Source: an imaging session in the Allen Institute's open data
# Visual cortex in a running mouse that stops to answer

This mouse ran about 2.2 km in 75 minutes. She was moving for 92% of her visual task, at a median 53 cm/s, and every time she reported a change of picture she braked to a standstill to do it. Her primary visual cortex fell quiet as she braked. A picture flashed during a rewarded stop evoked only a quarter of its usual pattern of activity. Three quarters of a second later the pattern was back at full strength.

The quieting was deepest in a band of cells 240–278 µm below the surface. That band was unusual in other ways. It answered pictures more slowly than the cells on either side, and by the end of the session it was almost as busy in front of a blank screen as during the task. Just 40 µm above it lay a sheet of very different cells, which were fast and marked both the appearance and the disappearance of a picture.

## The circuit and the experiment

In the standard account of primary visual cortex, signals from the thalamus arrive mainly in layer 4, pass up to layers 2 and 3, and leave through both the upper and the deep layers. Running is known to raise visual responses in the cortex and already in the thalamus (Aydın et al., 2018, Nature Communications).

Here 3,525 neurons were followed in a column 400 µm wide, at eight depths from 43 to 317 µm, each imaged about 9.5 times a second. The mouse, a five-month-old female, ran on a disc with her head fixed. She made the calcium sensor jGCaMP8s in neurons of all classes, tethered to ribosomes so that it stays mostly in cell bodies. Excitatory and inhibitory cells are therefore mixed. Responses are given as the percent rise in fluorescence (ΔF/F) from just before a flash, and "activity" means the summed size of calcium events, a stand-in for firing.

She was at a training stage of a change-detection task. One of eight natural pictures flashed for 250 ms every 750 ms, and a lick 150–750 ms after a change of picture earned water. The hour of task had five minutes of blank grey screen on either side, and a short film ended the session. She earned 109 rewards from 309 changes. She was slow, with a median rewarded lick at 0.60 s, and 31 further answers came just too late.

The basic picture code was as expected. Of all cells, 89% distinguished among the pictures. Forty percent were strongly driven by at least one, and half of those by only one. During steady running, the population identified the picture on 99.7% of single flashes. All the measurements below come from this one session.

## 1. The column falls quiet when the mouse brakes to lick

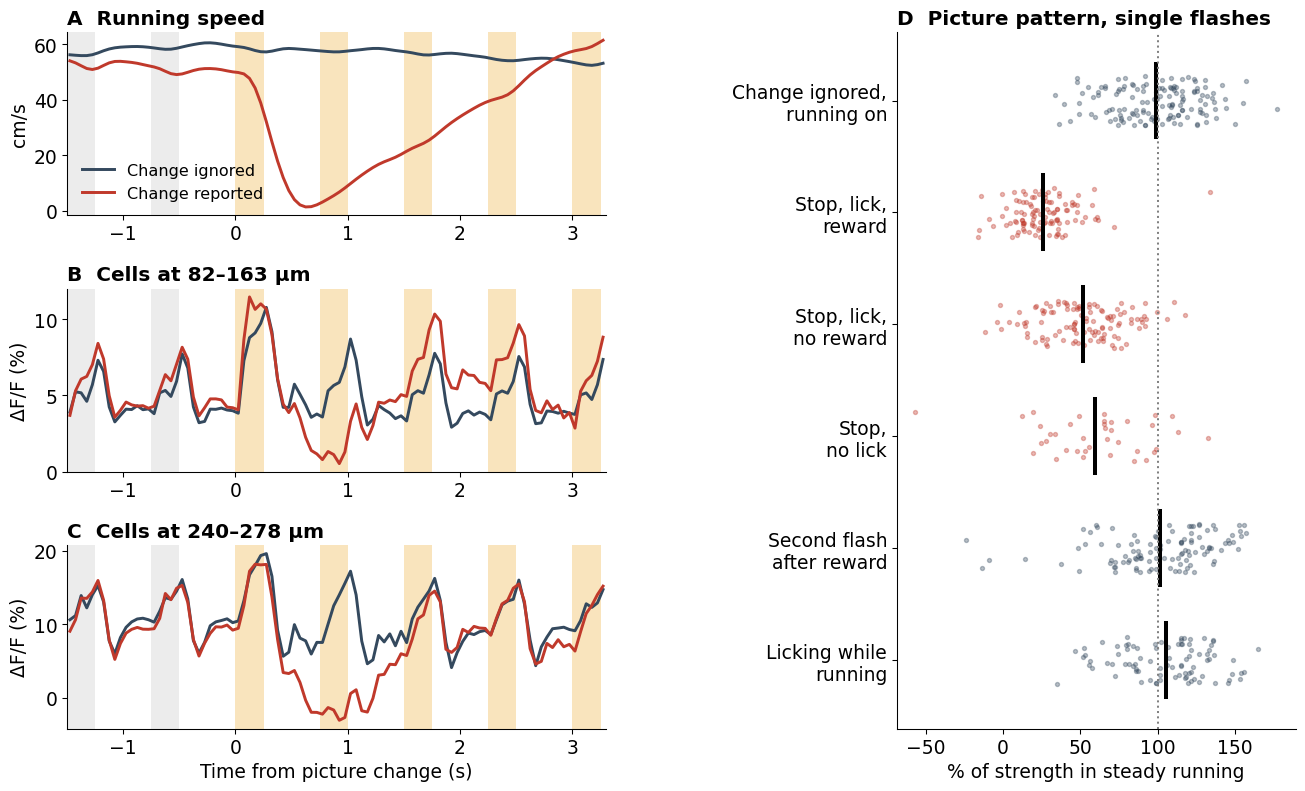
*A–C: averages around a change of picture; grey bars are flashes of the old picture, amber bars the new one. D: how strongly each flash evoked its picture's usual pattern. The top two rows are the first repeat after a change.*

When she reported a change, she began to slow at about 0.15 s and stood still by 0.48 s. Activity across the column then dropped to 40% of its normal level for that moment in the flash cycle. Over the following second or so, 43% of cells were reliably suppressed and only 3.5% were excited. At 240 µm, 64% were suppressed.

The first repeat of the new picture arrived during this lull. It evoked that picture's pattern at 26% of its running strength, against 99% when she ignored the change and ran on. The pattern fell to 17% in the 240–278 µm band, 22% at 82–163 µm and 40% at 317 µm. What remained still identified the picture on 86% of these flashes. By the next flash, with the mouse back up to only 24 cm/s, the strength was 102% and total activity overshot by about a third.

Water was not needed to start the lull. In 124 stops with an unrewarded lick, activity dropped nearly as far, to 43%. Those lulls were shorter, and the next flash evoked a normal amount of activity but only half the usual pattern. Licking was not sufficient either. Flashes seen while she licked and ran, nearly all just after a reward, had a strength of 105%, and 27 bouts of licking begun while she was already standing brought no lull. In 56 stops without any lick, which were more gradual, activity fell only to 73%, although the pattern still fell to about 60%.

A jolt that shifted the brain out of focus should affect quiet cells as well as busy ones. Instead, raw fluorescence fell by about 1% in the least active tenth of cells and by 9% in the most active tenth.

One candidate mechanism is a sudden withdrawal of the drive that running supplies through the thalamus and through local interneurons, which are known to follow locomotion (Pakan et al., 2016, eLife). It cannot be the whole account, because activity recovered when she stayed still. The deeper lull with licking could reflect the harder braking or a signal tied to the act of answering. No eye measurements were available, and a squint or an eye movement at each stop could also produce it.

## 2. Standing still changes which cells respond

If running simply turned up the volume, longer pauses should leave the cortex weakly responsive. Overall they did not. On 138 flashes seen after at least a second of standing, total activity was 91% of the running level, with the deep band down to about 70% and the cells above it slightly up. The differences between pictures were also about as large as in running (97%, with a wide uncertainty of 67–133%).

But the pictures now drove substantially different cells. On a scale where 1 means the same pattern, standing and running responses had a similarity of 0.34, ranging from about 0.2 in the deep band to 0.6 at 317 µm. Running flashes taken from the same parts of the session scored 0.95. A readout built on the running patterns identified only 71% of standing flashes. She was licking around some 60% of these flashes, but the similarity was as low without them.

So the brief lull and sustained standing are different conditions. The first is mainly a loss of activity and the second mainly a rearrangement. My guess is that the eye rests in a different position when she stands, which would put a different part of each picture on these cells' receptive fields. A change in tuning with arousal is also possible. She stood so rarely that this result rests on just 29 short stretches of flashes, and four pauses supplied about two thirds of the flashes.

## 3. A thin sheet of cells answers first and marks the picture's end

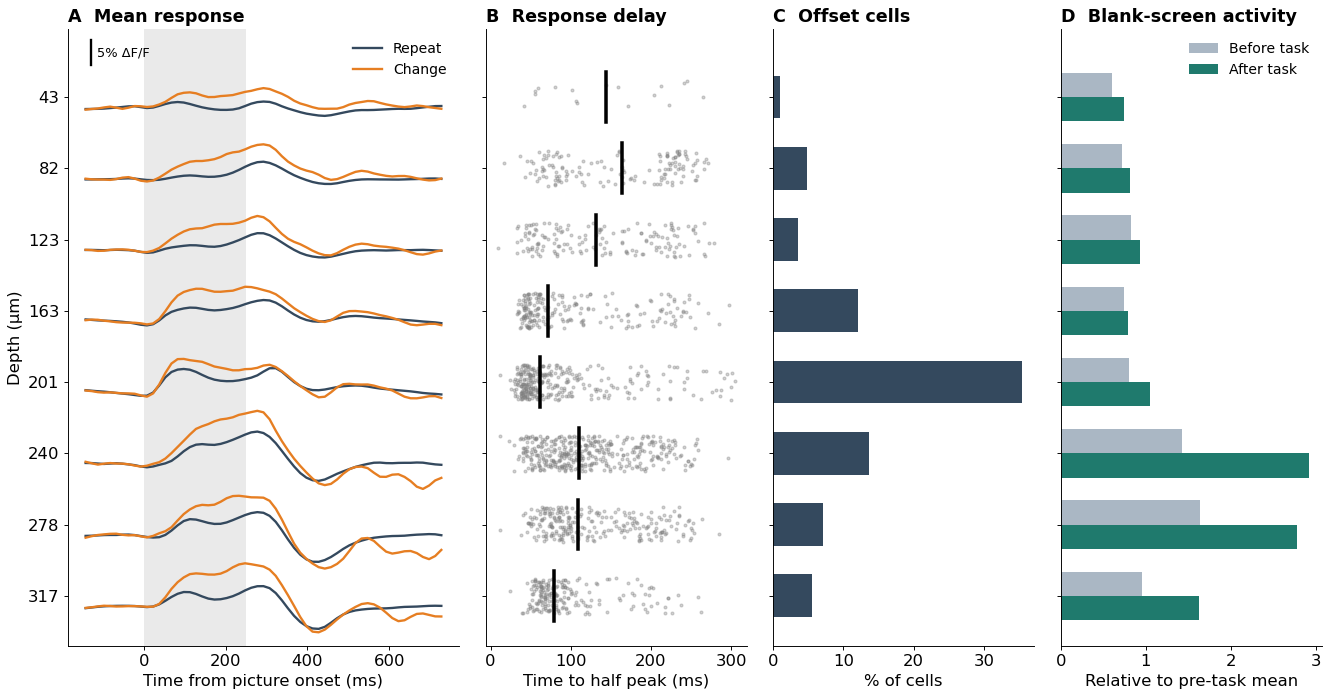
*A: mean response at each depth while the mouse ran on; shading marks the picture. B: each dot is a responsive cell, and bars are medians, which near the surface fall between an early and a late cluster. C: cells that respond when a picture disappears. D: activity with no picture on the screen.*

Cells at 201 µm reached half of their peak response to a preferred picture in a median 61 ms. Cells at 163 µm followed at 72 ms. Nearer the surface, at 82 and 123 µm, cells split into an early cluster near 80 ms and a late one near 215 ms. The late cluster belonged mostly to repeated pictures, and a changed picture was answered at both depths in a median 85 ms. Below the fast sheet the order was not a simple progression. The band at 240–278 µm took about 110 ms, while the deepest cells, at 317 µm, took only 80 ms. The order held among cells with responses of similar size. Timing this fine is possible because the flashes fell at many different moments between imaging frames.

The fast sheet also signalled disappearance. At 201 µm, 35% of cells gave a sharp response to the offset of at least one picture, peaking about 70 ms after it vanished. The share was 12–14% in the two neighbouring planes and 7% or less elsewhere. Most of the sheet's offset cells (123 of 195) also responded to the onset of a different picture. That would fit a cell that detects a particular local step in brightness, which can be produced by one picture arriving or by another leaving.

The deep cells did the opposite at offset. About 180 ms after the picture ended, roughly 85% of cells at 278 and 317 µm dipped below the level they held later in the grey interval. A wave of inhibition recruited by the offset response would explain this, although inhibition was not measured.

Short delays and offset responses suggest that the sheet receives direct thalamic input. Cell bodies at 201–240 µm were about 10.4 µm across, barely smaller than those above, and grew to 12.5 µm at 317 µm. This would fit layer 4 lying over the top of layer 5. The depths are shallow for those layers, so the assignment is a guess. The functional boundary is firmer: a step of 40 µm nearly doubled the delay.

## 4. Repetition removes most of the early response of the upper layers

A changed picture drove 35% of cells more strongly than the same picture repeated, and only 3% less strongly. When she ignored a change and ran on, the mean response declined from 5.2% on the first flash to 4.0% on the second, 2.3% on the fifth and 1.9% on the eighth.

The loss depended on depth and on time within the flash. In the first 170 ms, cells at 82–163 µm gave 4.2% to a change and only 1.1% to a well-repeated picture. In the fast sheet the figures were 6.0% and 3.5%. A dip in stray screen light during each picture lowers these readings by about half a percentage point. Allowing for it, a change was about three times as effective as a repeat in the upper cells and 1.7 times in the sheet. The deep band, at 1.9, and the deepest cells, at 2.4, lay between. The sheet thus kept announcing each flash, while the cells above it responded promptly mainly when the picture had changed.

What survived repetition near the surface was a late wave. At 82 µm, between a fifth and two fifths of responsive cells took more than 200 ms to reach half their peak, the higher share when weak responses are counted. In the fast sheet about 9% did. This wave began while the picture was still on, so it was not simply an offset response. It peaked near 290 ms, about 180 ms after the small first peak.

Network models with synapses that weaken on use reproduce both neural responses and mouse errors in this task (Hu et al., 2021, PLoS Computational Biology). Some of the weakening here may happen between the fast sheet and the upper layers. However, the two lost similar absolute amounts, so a firing threshold acting on an already weakened input would also fit. The late wave could be feedback from other areas. It could also be one cycle of the 5 Hz rhythm that familiar stimuli evoke in this area (Gao et al., 2021, Journal of Neuroscience). A single flash duration cannot separate these possibilities.

## 5. The deep band stays busy after the pictures stop

Before the task, the 240–278 µm band was already about twice as active on the blank screen as the cells above it. Its activity stepped up when the flashes began, and it barely stepped back down when they ended. On the final blank screen it was 1.9 times as active as on the first, with 83% of its cells showing a rise. That was 93% of its level late in the task. Cells at 317 µm rose 1.7-fold, while those at 82–163 µm rose only 1.1-fold.

She ran through 99% of both blank periods, and the band's rise was still 1.8-fold at matched speeds. The focus moved by no more than 1.5 µm over the session, and the larger fluctuations were also present in the raw fluorescence.

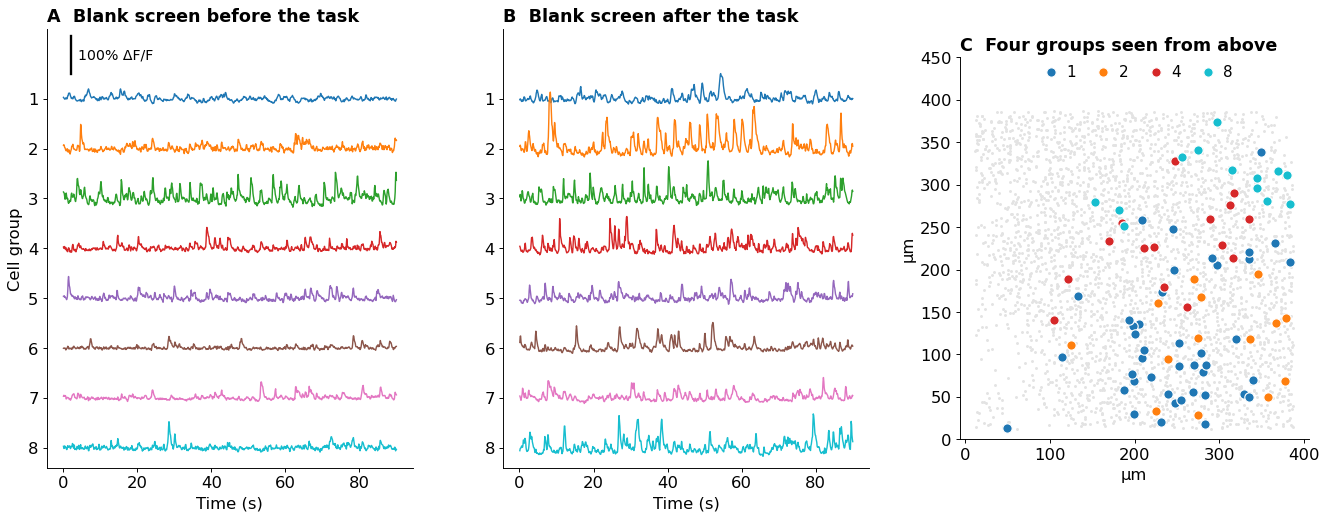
*A, B: mean signal of the eight most frequently bursting groups of cells, over 90 s of each blank period. The groups were picked after the task, which favours B. C: positions of the members of four groups, pooled over depth.*

Part of this activity came as bursts, about 0.6 s long, in small groups of cells. Fifteen groups of 13 to 116 cells could be recognised early in the final blank period, and all held together later in it. Members had a typical pairwise correlation of 0.12, against 0.01 for their immediate neighbours. A typical group reached through seven of the eight depths and was loosely clustered sideways, with members 127 µm apart against 184 µm by chance. The most frequently bursting groups drew heavily on the deep band. Groups picked evenly from both blank periods burst about twice as often after the task, but those that stood out before it burst no more often afterwards.

The bursts were not replays of whole pictures. No moment of the final blank period matched a picture's pattern with a correlation above 0.17, whereas a typical real flash scored 0.32. Ten of the fifteen groups were also correlated before the first picture was shown, though only weakly, at about 0.04. Their activity did have something in common with vision. Strongly coactive pairs in the band responded alike to the pictures (correlation 0.22, against 0.05 for all pairs) and to the film (0.27, against 0.07), which came only afterwards.

Some groups of coactive cells in the upper layers are known to persist for weeks (Pérez-Ortega et al., 2021, eLife). The groups here probably reflect standing connections or shared input among cells that look at the same place and feature. My guess is that the hour changed which of them ignite easily. Whether the cause was the task, prolonged exercise or a slow change in arousal or pupil size cannot be told from one session.

## 6. The change signal outlasts the mouse's answers

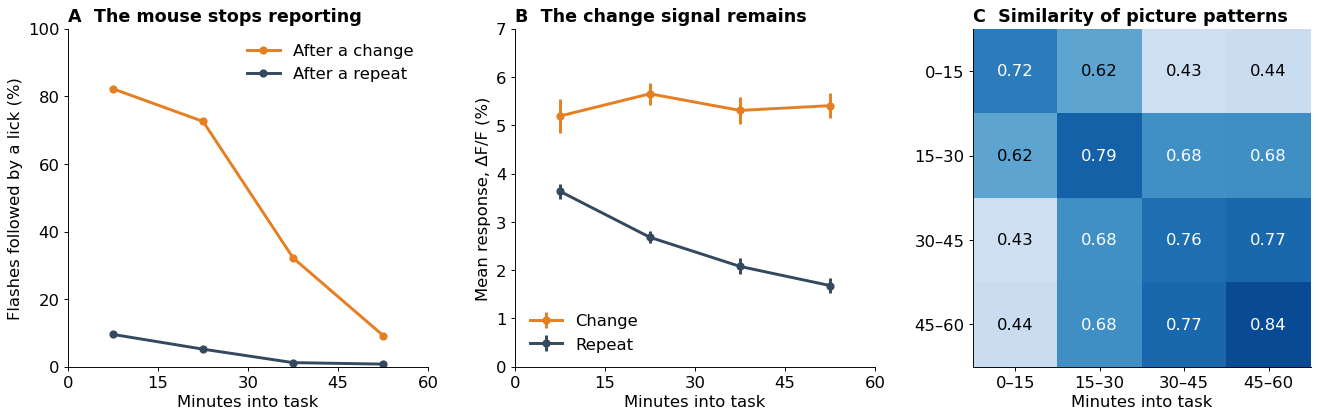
*A: flashes followed by a lick within 1.15 s, which includes late answers. B: mean response of all cells, as the rise from just before the flash. C: correlation between picture patterns from separate sets of flashes; the diagonal shows repeatability within a quarter of an hour.*

She answered 82% of changes in the first quarter of an hour and 9% in the last, while continuing to run. The cortical response to a change did not follow her. It was 5.2% at the start and 5.4% at the end. The response to repeats, however, halved from 3.6% to 1.7%, and it did so even on flashes far from any lick. About half of that loss came from a rising level between flashes, and total activity during repeats fell by only about 15%. A randomly chosen change outdid a randomly chosen repeat 72% of the time in the first quarter and 88% in the last. That gain was essentially complete by the second quarter, when she still answered 73% of changes, so it did not track her withdrawal.

The cortex may not have been wholly unrelated to her choices. In roughly the first 150 ms, before she braked, reported changes evoked a fluorescence response about a fifth larger than ignored ones, after allowing for the pictures, her speed and the time in the session (p = 0.008). No such difference appeared on the preceding flash, but in calcium events the effect was smaller and not reliable. In any case, ignored changes evoked about twice the early response of repeats.

Her lapse probably arose downstream, perhaps as water lost its value. The fading response to repeats could be slow habituation on top of a busier background. It could also mean that engagement had been holding adaptation in check. Time and motivation changed together, so the session cannot decide.

## 7. The picture patterns shift in the first half hour

The set of cells answering each picture also moved. Patterns from the first and last quarters correlated at 0.44, although they were repeatable at 0.72 and 0.84 within those quarters. The shift was largely over by 30 minutes, and the last two quarters matched each other as well as the third matched itself. It persisted at matched running speeds and away from licks.

The shift was greatest in the deep band, where early and late patterns correlated at 0.30. It was least among the large cells at 317 µm, at 0.66, although their responses were also the most repeatable. Enough was conserved that the early patterns still identified 90% of late flashes.

With the focus stable, a slow change in gaze, pupil or arousal is a more economical explanation than rewiring, although none of these was measured. My guess is that this shift and the rearrangement on standing share a cause. In both, the pictures stayed the same while the cells that answered them changed, most of all in the deep band.

